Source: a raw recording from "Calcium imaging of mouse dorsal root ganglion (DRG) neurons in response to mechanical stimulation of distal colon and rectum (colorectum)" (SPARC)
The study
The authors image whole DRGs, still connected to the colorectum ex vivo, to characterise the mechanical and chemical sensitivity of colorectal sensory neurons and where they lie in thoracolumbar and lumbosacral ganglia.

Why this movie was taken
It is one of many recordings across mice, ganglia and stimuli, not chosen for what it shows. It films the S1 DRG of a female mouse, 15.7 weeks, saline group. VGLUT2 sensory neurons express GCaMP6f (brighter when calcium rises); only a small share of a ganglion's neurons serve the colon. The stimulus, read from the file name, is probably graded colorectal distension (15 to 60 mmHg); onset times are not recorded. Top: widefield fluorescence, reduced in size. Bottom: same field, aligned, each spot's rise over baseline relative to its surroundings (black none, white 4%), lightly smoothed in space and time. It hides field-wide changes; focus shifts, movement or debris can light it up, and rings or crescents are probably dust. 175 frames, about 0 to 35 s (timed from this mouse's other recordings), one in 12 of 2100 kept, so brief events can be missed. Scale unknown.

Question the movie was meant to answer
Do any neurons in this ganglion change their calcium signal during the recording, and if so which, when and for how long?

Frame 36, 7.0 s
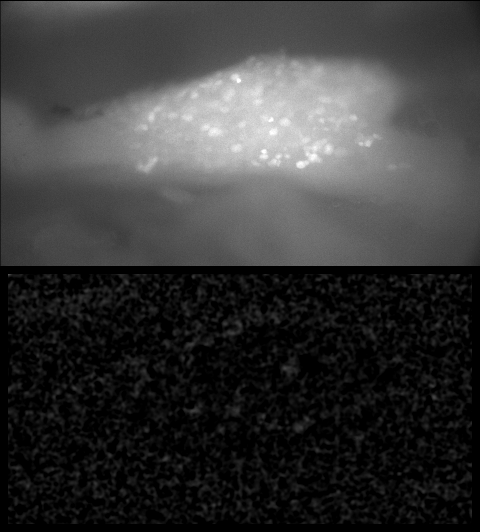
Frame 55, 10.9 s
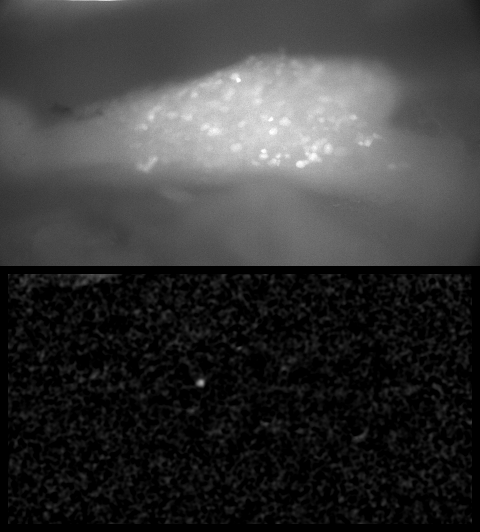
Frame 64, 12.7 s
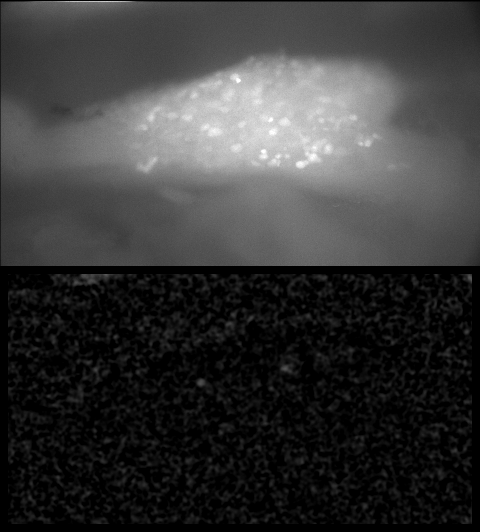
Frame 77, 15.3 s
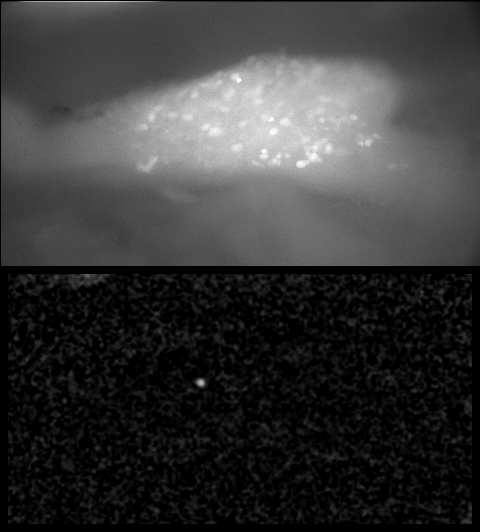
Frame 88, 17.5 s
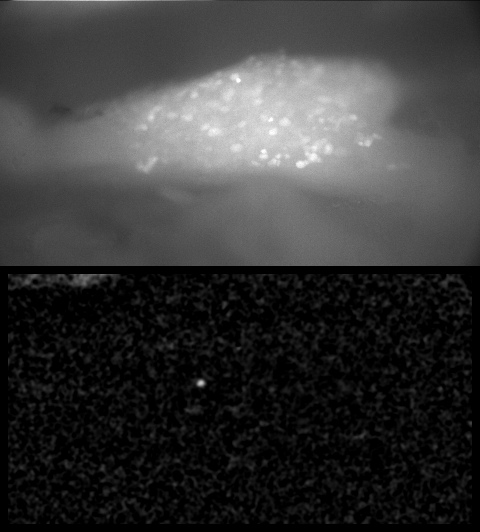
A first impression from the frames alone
One neuron's calcium rises largely follow repeated pulls on the preparation. Seen: the soma brightens during pulls at about 6.8-10.8, 12.5-17.2 and 19-24 s, and its first three active periods each fade as the tissue slips back. Its restarts near 12.3-12.7, 19.1 and 25.5 s come as the tissue is pulled aside. The signal stays compact and round, holds while thin streaks disappear at 23.7 s, and changes while displacement is steady, so registration error alone is a poor explanation. Inference: whatever tugs the ganglion, plausibly stepped distension of the attached bowel, also drives this cell. Traction on its axon, root or soma could do the same. If the pulls are distension steps, ganglion displacement could serve as a timing marker in recordings that lack pressure onsets.

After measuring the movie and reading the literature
Gut-stretch neurons fade at the strongest step
A sensory nerve cell in a mouse ganglion brightens with three stepwise pulls on the tissue, almost certainly steps of bowel inflation, but gives only short, weak signals during the fourth and largest, as do two cells in a second mouse.

One sensory neuron in this S1 ganglion turns on and off with a series of pulls on the tissue, very probably the steps of bowel distension. What could not be tested comes first: pressure was not recorded, nobody tugged the nerve alone, and the steps always rose in size.

The distension file was already motion-corrected, so movement was recovered from black borders and from dust sliding across the aligned tissue. Both show four plateaus of rising size (1.4, 2.5, 3.2, 3.9 px), like the published 15, 30, 45 and 60 mmHg in 5-s steps. A graded staircase appears in 4 of 4 distension recordings from three mice; 2 of 2 shear recordings show one plateau.

The neuron peaks at 6.2% over its surroundings; none of 300 random spots exceeds 3.1%. It starts promptly with steps 2 and 3, late in step 1, and halves 0.6-0.8 s after each ends. A repeat recording, with steps 0.5-1 s later, shows the same pattern. Smoothing in the display cannot make this, because I measured the unsmoothed top panel; its frames are single kept frames 0.2 s apart, so shorter events could be missed.

The first reader missed that the cell does not follow the size of the pull. In step 4 its second-half mean is 0.58% against 4.76% in step 3 (repeat 1.15 against 3.08). It is not silent: there is a rise at the start and a blip at 28.8 s. The two compact step-locked cells found in L6 of another mouse are also weakest in step 4. That makes 3 of 3 cells in 2 mice.

Several results limit this. Movement hides cells in step 4: my rule recovered only 39-46 of 100 injected 5% spots per movie, so the count is biased and no cell served as positive control. Neighbour contrast is unchanged in the main movie but falls up to 6% in the others, too little to remove most of a response but not nothing. The L6 cells decline overall across the four steps, which favours fatigue; the S1 cell grows until step 3, which does not. The cause of the weak step is therefore untested. Giving the largest step first would separate fatigue from pressure.

That distension excites such neurons and moves the ganglion is published (PMC7991386). I found no colorectal afferent described as weakening at the top pressure; the nearest is a rare bladder class inhibited by noxious stimuli (PMC13254814). The firmer gain is practical: displacement supplies step times for recordings that lack them.

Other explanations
1. Movement or registration artefact makes the signal: under 3%. Compact; no random spot reaches half its peak in the main movie beyond 3.1%; largest movement gives least signal.
2. Traction on axon, root or soma: about 8%. Time-locked equally well, but weakest at the largest pull and late in step 1. Needs the nerve-tug test; cannot be run here.
3. Step-4 loss is optical: about 20%. For: neighbour contrast falls in step 4 in the repeat (0.963 to 0.938) and in L6 (0.950 to 0.889; 0.980 to 0.948). Against: unchanged in the main movie (0.972 to 0.968), falls of 0-6% cannot remove most of a response, brief rises visible at full displacement, no shifted soma within 4 px.
4. Pressure failed in step 4: about 5%; displacement held.
5. Fatigue or run-down from earlier steps rather than pressure. Steps always rose, so untestable. The L6 cells decline overall from step 1 to step 4, which favours this; the S1 cell grows until step 3, which does not.
6. Chance coincidence: p<0.01 in each of 2 trials.
7. Selection: in step 4 movement edges hide cells. Of 100 injected 5% spots per movie only 43, 39 and 46 passed my compactness rule (4, 5 and 13 at 2.5%). Cells responding best at step 4 may exist and be missed, so '3 of 3' is not a population estimate.

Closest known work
PMC7991386 (opened, passages): same preparation, steps, distension-driven somata and ganglion movement. Left as new: weak response at the top step, movement as a clock.
PMC6513768 (opened, passages): same laboratory, 791 neurons, 5-s steps; no muscular-mucosal cells in S1. This S1 cell is active in distension and shear movies, but shear also moved the ganglion and may have distended the bowel, so no class is claimed. No loss at the top pressure in the passages read.
PMC13254814 (opened, passages): bladder afferents; some plateau, and a rare constitutively firing class is inhibited by noxious stimuli. Nearest to weak step 4, but another organ, and our S1 cell is quiet at rest.
PMC4983075 (abstract only): bladder afferent firing depends on prior activity; relevant to fatigue.

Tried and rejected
First ROI was 6 px too high because I misjudged the panel offset and showed nothing; redone in a check. Residual shift alone hid the staircase because the distension files are already aligned. Whole-movie correlation fails for this cell and is a poor test, since random spots correlate through dust. A search for a positive-control cell responding in step 4 found none that passed the compactness rule and was step-locked, in any of 4 distension movies; injected spots show that search is weak. Not run: full-rate 2100-frame data, synchronised pressure, nerve tug, reversed step order. Literature searches: checks.

